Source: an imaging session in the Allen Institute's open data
# One cell, one picture: specialists among the somatostatin neurons of a trained mouse's visual cortex

Somatostatin interneurons are usually described as cells that add up the activity around them and return it as inhibition. A cell that sums many neighbours should respond to many things. In this mouse, a quarter of them did the opposite. Each answered one of eight well-known pictures, strongly and flash after flash, and almost ignored the other seven. When a film came on and the mouse ran, nearly all of these specialists stayed quiet, while somatostatin cells that had responded modestly or hardly at all to the pictures became intensely active. A third, small group became active in the gaps between pictures.

The specialists were fussy in a second way. For several of them, the strength of the response depended mostly on a small difference in where the eye was pointing. In this animal, the inhibitory cells at work changed with the picture, the kind of stimulus and the direction of gaze.

## The circuit and the experiment

Somatostatin (Sst) cells inhibit the dendrites of pyramidal neurons, the main excitatory cells of the cortex. Other work shows that they are driven by local pyramidal cells, prefer large stimuli, and trade inhibition with a second class of interneuron, the VIP cells (Dipoppa et al., 2018; Millman et al., 2020). Experience matters too. In layer 4 of primary visual cortex, Sst cells become more active as a grating grows familiar over days (Hayden et al., 2021).

This Allen Institute session followed 68 Sst cells in one adult female mouse, using the calcium indicator GCaMP6f at about 11 frames per second. The cells lay 103 to 227 micrometres deep, at two depths in each of four areas: 24 in primary visual cortex (V1), and 11, 20 and 13 in the higher visual areas LM, AL and AM. Responses are given as the percentage rise above a cell's resting brightness, and group values are medians.

For an hour, a natural picture flashed for a quarter of a second every three quarters of a second. After several repeats it changed to another of the eight, and the mouse could lick for water. She had seen these pictures in 18 earlier sessions. On this day, for the first time, flashes were occasionally left out, 195 in all. Five minutes of grey screen came before and after the task, and ten repeats of a 30-second film closed the session.

The mouse worked for about 17 minutes, catching 38 of 58 changes, and then gave up, catching 3 of the remaining 245. She ran for under 2% of the task but for 80% of the film.

## A quarter of the cells answer a single picture

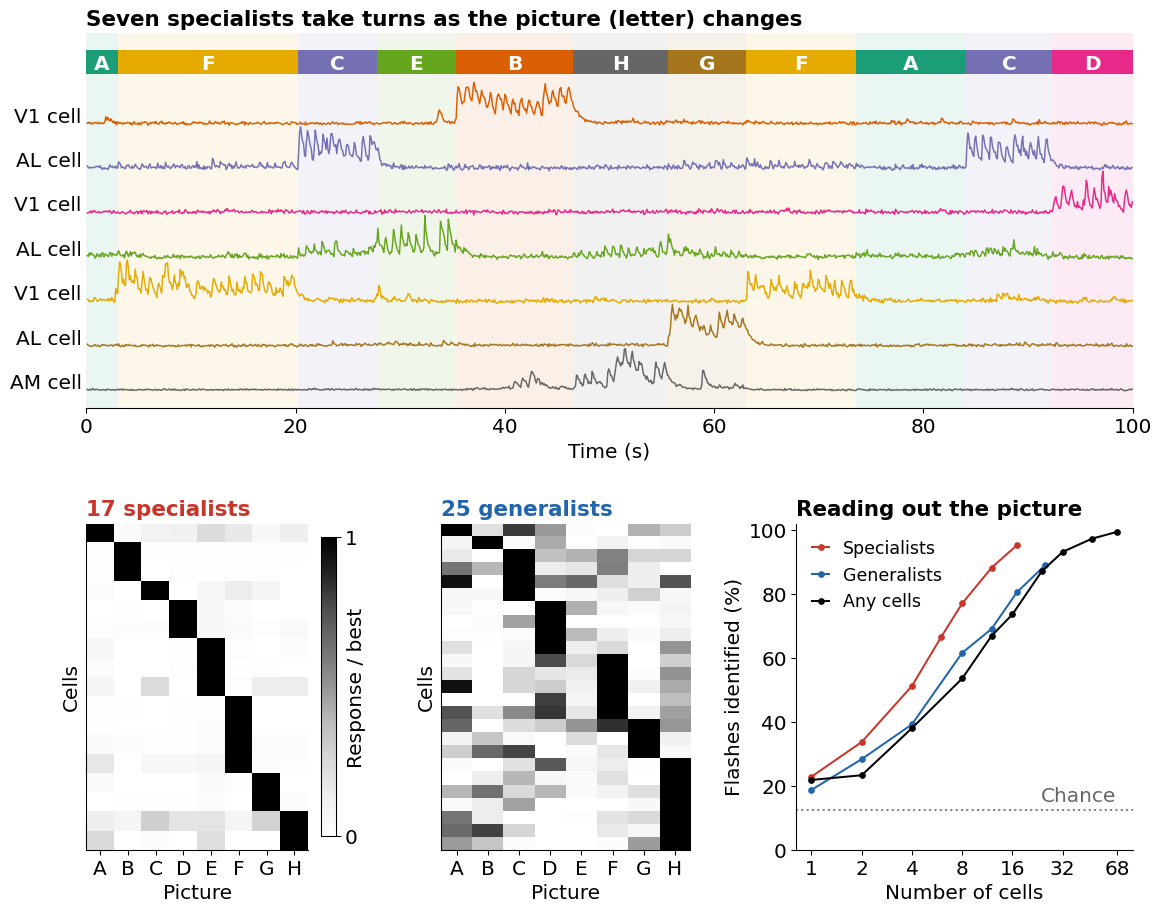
The upper panel shows seven cells taking turns as the pictures change, each tooth in a trace marking one flash. In all, 42 cells responded to their best picture by more than 10%, leaving aside five "blank cells" described below. In 17 of the 42, called specialists here, the second-best picture gave less than a third of the best response. The other 25 are called generalists. The remaining 21 cells responded only weakly. These names are conveniences, and the boundaries between them are a matter of choice.

Most specialists were far inside that boundary. Their best picture raised their brightness by 106%, and the runner-up gave only 5% as much. Generalists reached 25%, with a runner-up 61% as effective. The specialists were therefore not feeble cells that just cleared threshold for one stimulus: they gave ten of the twelve largest responses among the 42. All 17 had the same favourite in both halves of the hour. Their signals came from the cell bodies, since the surrounding tissue brightened by only about 7%.

Nine specialists lay in V1, five in AL and three in AM. None appeared in LM, but 11 cells are too few to make much of that. Between them they covered all eight pictures, though two pictures had only a single cell each, one of them erratic. The typical specialist was halfway to its peak 0.12 seconds after the flash began. Three got there only as their picture disappeared.

Their activity was sparse but dependable. A specialist produced a distinct calcium event, presumably a burst of spikes, on 72% of flashes of its own picture and 2% of other flashes. For generalists the figures were 16% and 4%. A typical flash drew events from just 4 of the 68 cells. The specialists' events varied in size in a roughly lognormal way, with the largest one in a hundred exceeding three times the median. On the grey screen these cells gave about one event a minute, and cells sharing a picture were no more correlated than other pairs.

The likely mechanism is selective input followed by a steep threshold. A cell driven mainly by pyramidal neurons that fire together for one picture would inherit their preference. The indicator under-reports isolated spikes, so the contrast is probably sharper in fluorescence than in firing.

## Seven cells can name the picture, whether or not the mouse cares

Because the specialists overlap so little, a few cells are enough to tell the pictures apart. In stretches of the session not used to fit the readout, the 68 cells identified the picture on 99% of single flashes, against 12.5% by chance. The 17 specialists alone reached 95%, and the 25 generalists 89%. Seven well-chosen cells reached 92%. Cells picked at random were less efficient: 8 gave 54% and 32 gave 93%.

The code also switched quickly. About 0.15 seconds after a change, a single imaging frame identified the new picture 87% of the time. The mouse's lick typically came at 0.41 seconds.

None of this depended on her taking part. The cells named the new picture on all 41 changes she caught and on 257 of the 262 she missed. The typical specialist's response was about the same size while she worked as after she stopped (ratio 1.05). Their selectivity is thus probably set by visual input, with little need for attention to the task. Whatever failed when she quit, these cells still had the picture.

## The film recruits different cells

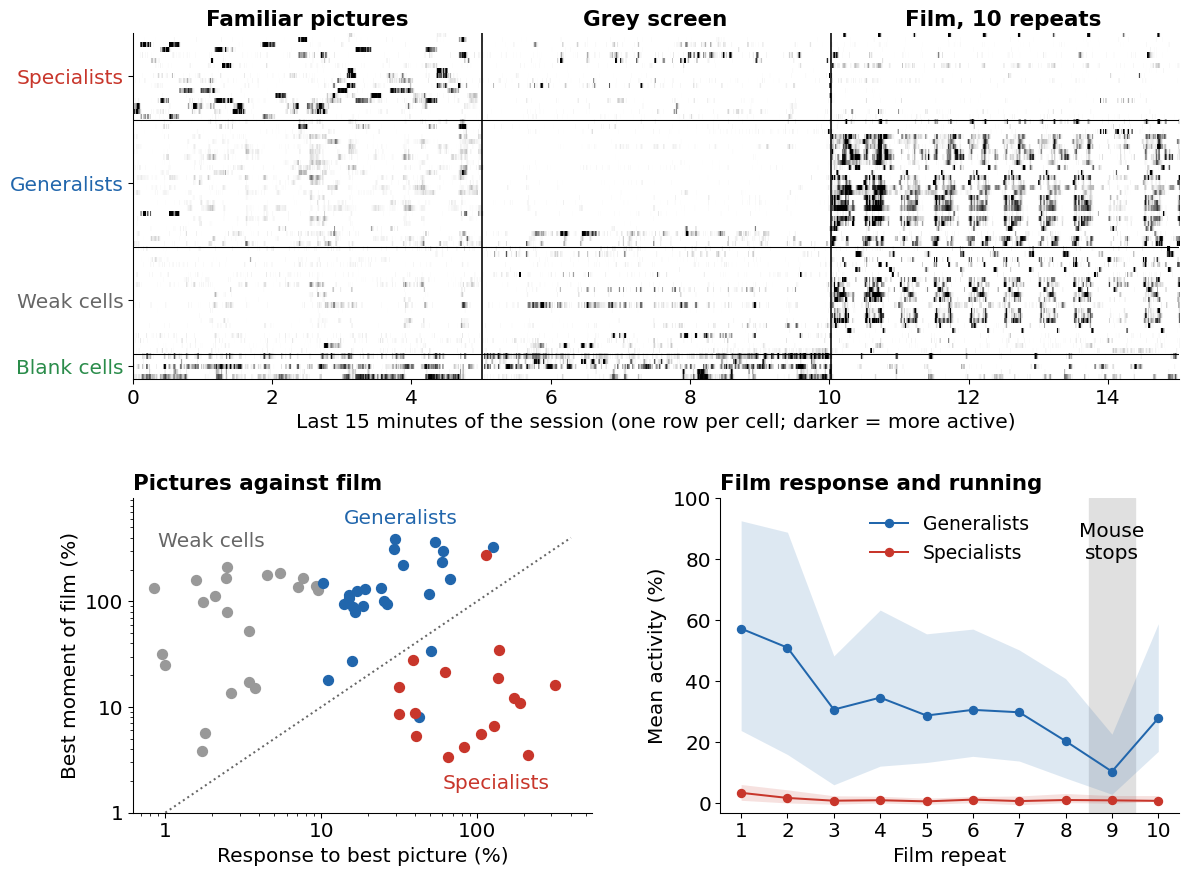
The upper panel follows all the cells from pictures, through grey, to film. The groups were defined from the task alone, yet they separate again when the film starts. Averaged over the film, specialists stood 1% above rest and generalists 30%. In 16 of the 17 specialists, even the best moment of the film fell short of their picture, typically by about eightfold. The exception was a V1 cell that responded strongly to one brief scene.

For 23 of the 25 generalists the order was reversed, and the best moment of the film raised the group by 117%. The weak cells changed most, from under 3% for their best picture to 111% for their best scene. Many Sst cells that looked nearly unresponsive for an hour were healthy visual neurons that the task did not engage. The generalists' activity was greatest in the first two repeats, at over 50%, and then settled near 30%.

Running probably explains part of this, but two pauses disagree on how much. Through the ninth repeat the mouse stood, licked at the spout and blinked often, her eye narrowed. The 32 generalists and weak cells that followed the film reliably fell to 26% of their running level, leaving generalists only a little more active than in the task, and recovered when she set off again. In a quiet pause of about 14 seconds in the third repeat, however, the same cells kept 75%, and generalists were still about four times as active as their task average. The film could therefore drive them without running, at least briefly.

Running in front of a grey screen raised generalists by less than 2%, so it probably amplifies a visual drive that must already be present. Earlier studies in V1 found that running boosts Sst cells during visual stimulation but not in darkness (Pakan et al., 2016; Dipoppa et al., 2018), although the second also saw a rise on grey.

Running does not account for the specialists' silence. They were just as quiet in the stationary repeat, and in the task brief movements went with responses about a third larger in specialists and generalists alike. Nor had they faded: in the last ten minutes of the task they still gave 81% of their average response. The two sets of cells appear to draw on different inputs. The film differs from the pictures in motion, content and familiarity, however, and so narrow a cell may simply never meet its feature in 30 seconds of footage.

## A small turn of the eye swaps the active cells

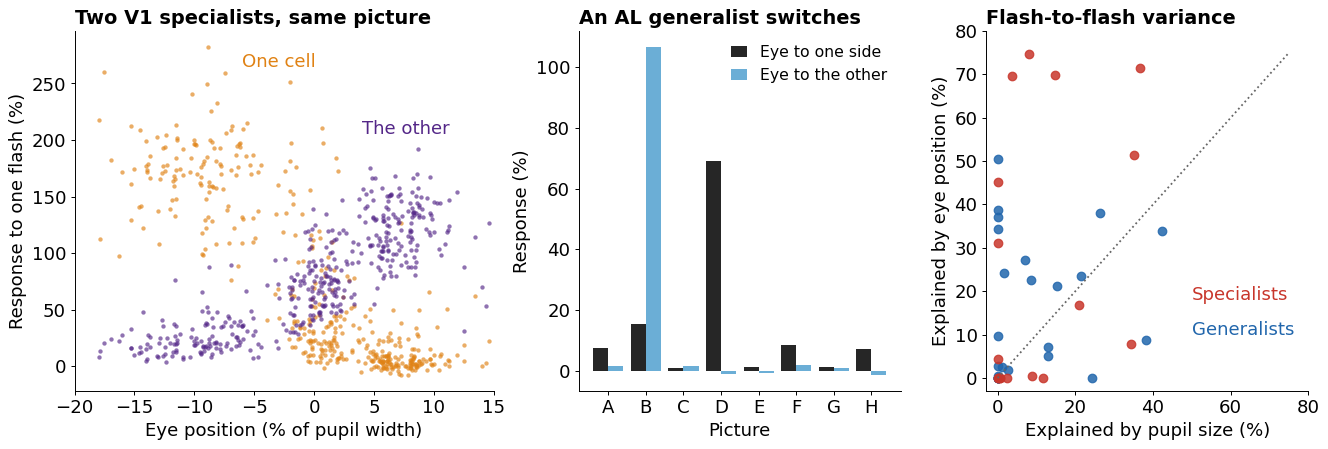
The mouse's eye wandered horizontally over a range equal to about a quarter of her pupil's width. That was enough to switch cells on and off. The left panel shows two V1 specialists for the same picture. With the eye toward one side, the first responded by 171% and the second by 26%. With the eye toward the other side, they gave 11% and 120%. Across 439 flashes of an identical picture, their responses were strongly opposed (correlation −0.74). With eye position accounted for, almost none of that opposition remained (−0.10). What looked like competition between two inhibitory cells was mostly the work of the eye.

Eye position predicted the response to the best picture in 24 of the 42 specialists and generalists. In those cells it typically explained 32% of the flash-to-flash variance, and in four specialists it explained 70 to 75%. The effect was prompt. When the eye jumped partway through a series of identical flashes, the 13 most sensitive cells changed in the expected direction within two flashes in 84% of cases. In the other cells, including the three most strongly responding specialists, gaze explained little or none of the response to the best picture.

Arousal is the obvious rival, since the eye tended to move one way as the pupil widened. But 15 cells preferred one direction and 9 the other. Eye position still explained 24% of the variance in these cells beyond pupil size, licking, wheel movement, brain motion and elapsed time together. In one V1 specialist, pupil size alone appeared to explain 37%, yet it added only 3% once gaze was known. A few cells did follow the pupil better than gaze, and one AM specialist began answering the other pictures too when the pupil was wide.

Gaze could also change which picture a cell preferred. Only 8 of the 25 generalists kept their favourite at both extremes of eye position. All 17 specialists did, though partly by definition, since a cell that switched would tend to count as a generalist. The AL cell in the middle panel exchanged one picture for another almost completely, so some generalists are quite selective at any one moment.

The probable cause is that the eye slides the picture across each cell's receptive field, the patch of the scene that drives it. A general gain signal tied to eye position would not raise one picture's response while abolishing another's. The gaze-sensitive specialists therefore seem to detect a particular feature at a particular place on the retina, rather than recognising the picture wherever it falls.

## Specialists respond at once, and generalists build up

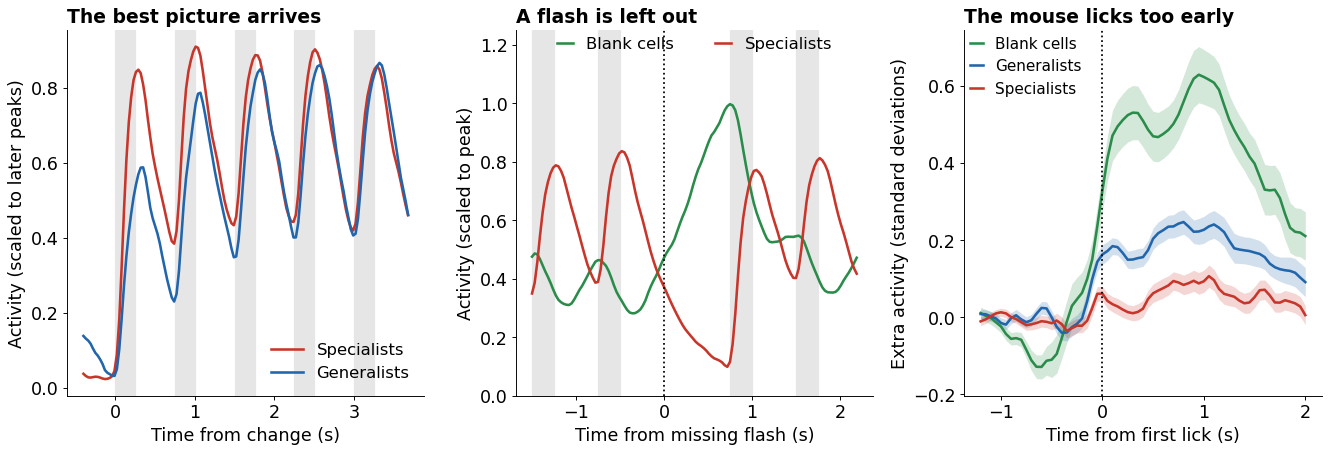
Grey bars in these panels mark flashes. When a specialist's picture arrived, the first flash already brought it to 92% of the peak it reached on flashes four to six. It did not tire either, and its peaks were as high after ten repeats as at the start. Generalists began at 61% and climbed over the next two flashes, with 22 of the 25 starting below their later level.

Some of this climb is calcium left over from the previous flash. However, fluorescence decayed at a similar rate in both groups, with time constants of 0.4 to 0.5 seconds. Allowing for that decay, the first flash drove specialists about 10% harder than later flashes, and generalists about 30% less. The size of the build-up depends on the decay assumed, but the difference between the groups persists.

Excitatory synapses onto Sst cells tend to strengthen with repeated use, and both rising and falling adaptation occur among V1 interneurons (Heintz et al., 2022). Such strengthening could explain the generalists, while the specialists' input may be powerful enough to need none. If so, a new picture meets its specialists' inhibition immediately, and broader inhibition follows over the next second or two.

## Five cells fill the gaps between pictures

When a flash was left out, 42 of the 68 cells were significantly less active than usual. Specialists showed almost no sign of expecting their picture, and their fluorescence simply decayed, as the middle panel shows.

Five cells did the opposite: two in V1, one in LM and two in AM, all within 145 micrometres of the surface. These blank cells typically dipped after each flash and climbed during the grey gap. When the flash failed to come, they kept climbing until the next one cut them off. They rose 16 to 95 percentage points above their level in an ordinary cycle, and did so even when the mouse was neither moving nor licking. Such ramps are better known in VIP cells. They are unexpected here, because Sst cells that respond to gratings are almost always excited by them (Bugeon et al., 2022).

Several things argue against calling this surprise. The climb generally began before the missing flash was due, although it steepened afterwards in the two V1 cells. The first ten omissions this mouse ever saw produced only a quarter of the average response, and there was no trend across the hour. The cells were also busy during the long grey periods, when nothing was due, giving 36 events a minute against 21 in the task and 9 in the film. They were not all alike, though. The two V1 cells were several times further above rest on grey than in the task, two others were about equally active in both, and one AM cell was more than twice as active amid the flashes.

The simplest reading is that pictures suppress these cells and a longer gap lets them recover, perhaps with an added rebound in that AM cell. Electrical recordings in the same task likewise found that ramps in visual cortex run on through an omission without a break (Nitzan and Buzsáki, 2025). The source of the suppression is unknown, though the picture-driven interneurons are candidates.

## The cells accompany a lick but give little warning of it

While she was working, the mouse began 112 distinct bouts of licking after a picture that had not changed. Population activity did not distinguish those flashes from ones she let pass, either just before the flash or in its first 0.2 seconds (scores of 0.46 and 0.49, where 0.5 is chance and 1 is perfect). It did no better at separating caught from missed changes, though there were only 58 to compare. Between 0.3 and 0.1 seconds before the lick, no single cell's fluorescence changed significantly, and group averages showed only marginal hints.

Activity rose clearly from about 0.1 seconds before the tongue reached the spout, as the right panel shows. By then the wheel and the brain had also begun to move. Over the next 0.8 seconds, 4 of the 5 blank cells and 16 of the 25 generalists were more active than the pictures alone would predict, against 3 of the 17 specialists, which were silent for most pictures anyway. The first instant of this rise may include movement artefact. The sustained part outlasted the brain's movement and accompanied a widening of the pupil. It probably reflects arousal or movement signals that arrive once the decision has been made.

## What this suggests

This session shows that neighbouring Sst cells can respond in very different ways, and that their average would describe few of them. Specialists report a particular picture promptly. Generalists build up with repetition and respond most when a running mouse watches a film. Blank cells fill the gaps between stimuli.

One guess is that training made the specialists. Over 18 sessions, the pyramidal cells activated by each picture may have strengthened their connections onto a few Sst cells, which could then damp that familiar pattern while letting a new one through. Their strength, their narrowness and their indifference to the film all fit this idea. But no unfamiliar still pictures were shown, and the same cells might have been just as selective before training. The dependence of many on gaze also suggests that any such memory would be tied to position on the retina.

The groups need not be separate cell types. Molecular subtypes of Sst cells differ in how they follow brain state, but have not shown clear differences in their visual responses (Bugeon et al., 2022). This mouse line also labels a small percentage of fast-spiking interneurons (Hu et al., 2013), which matters most for a group as small as the blank cells. All the proportions come from one mouse on one day, and from cells active enough to be seen. The targets of these cells were not recorded, so their effect on the rest of the circuit remains an inference.

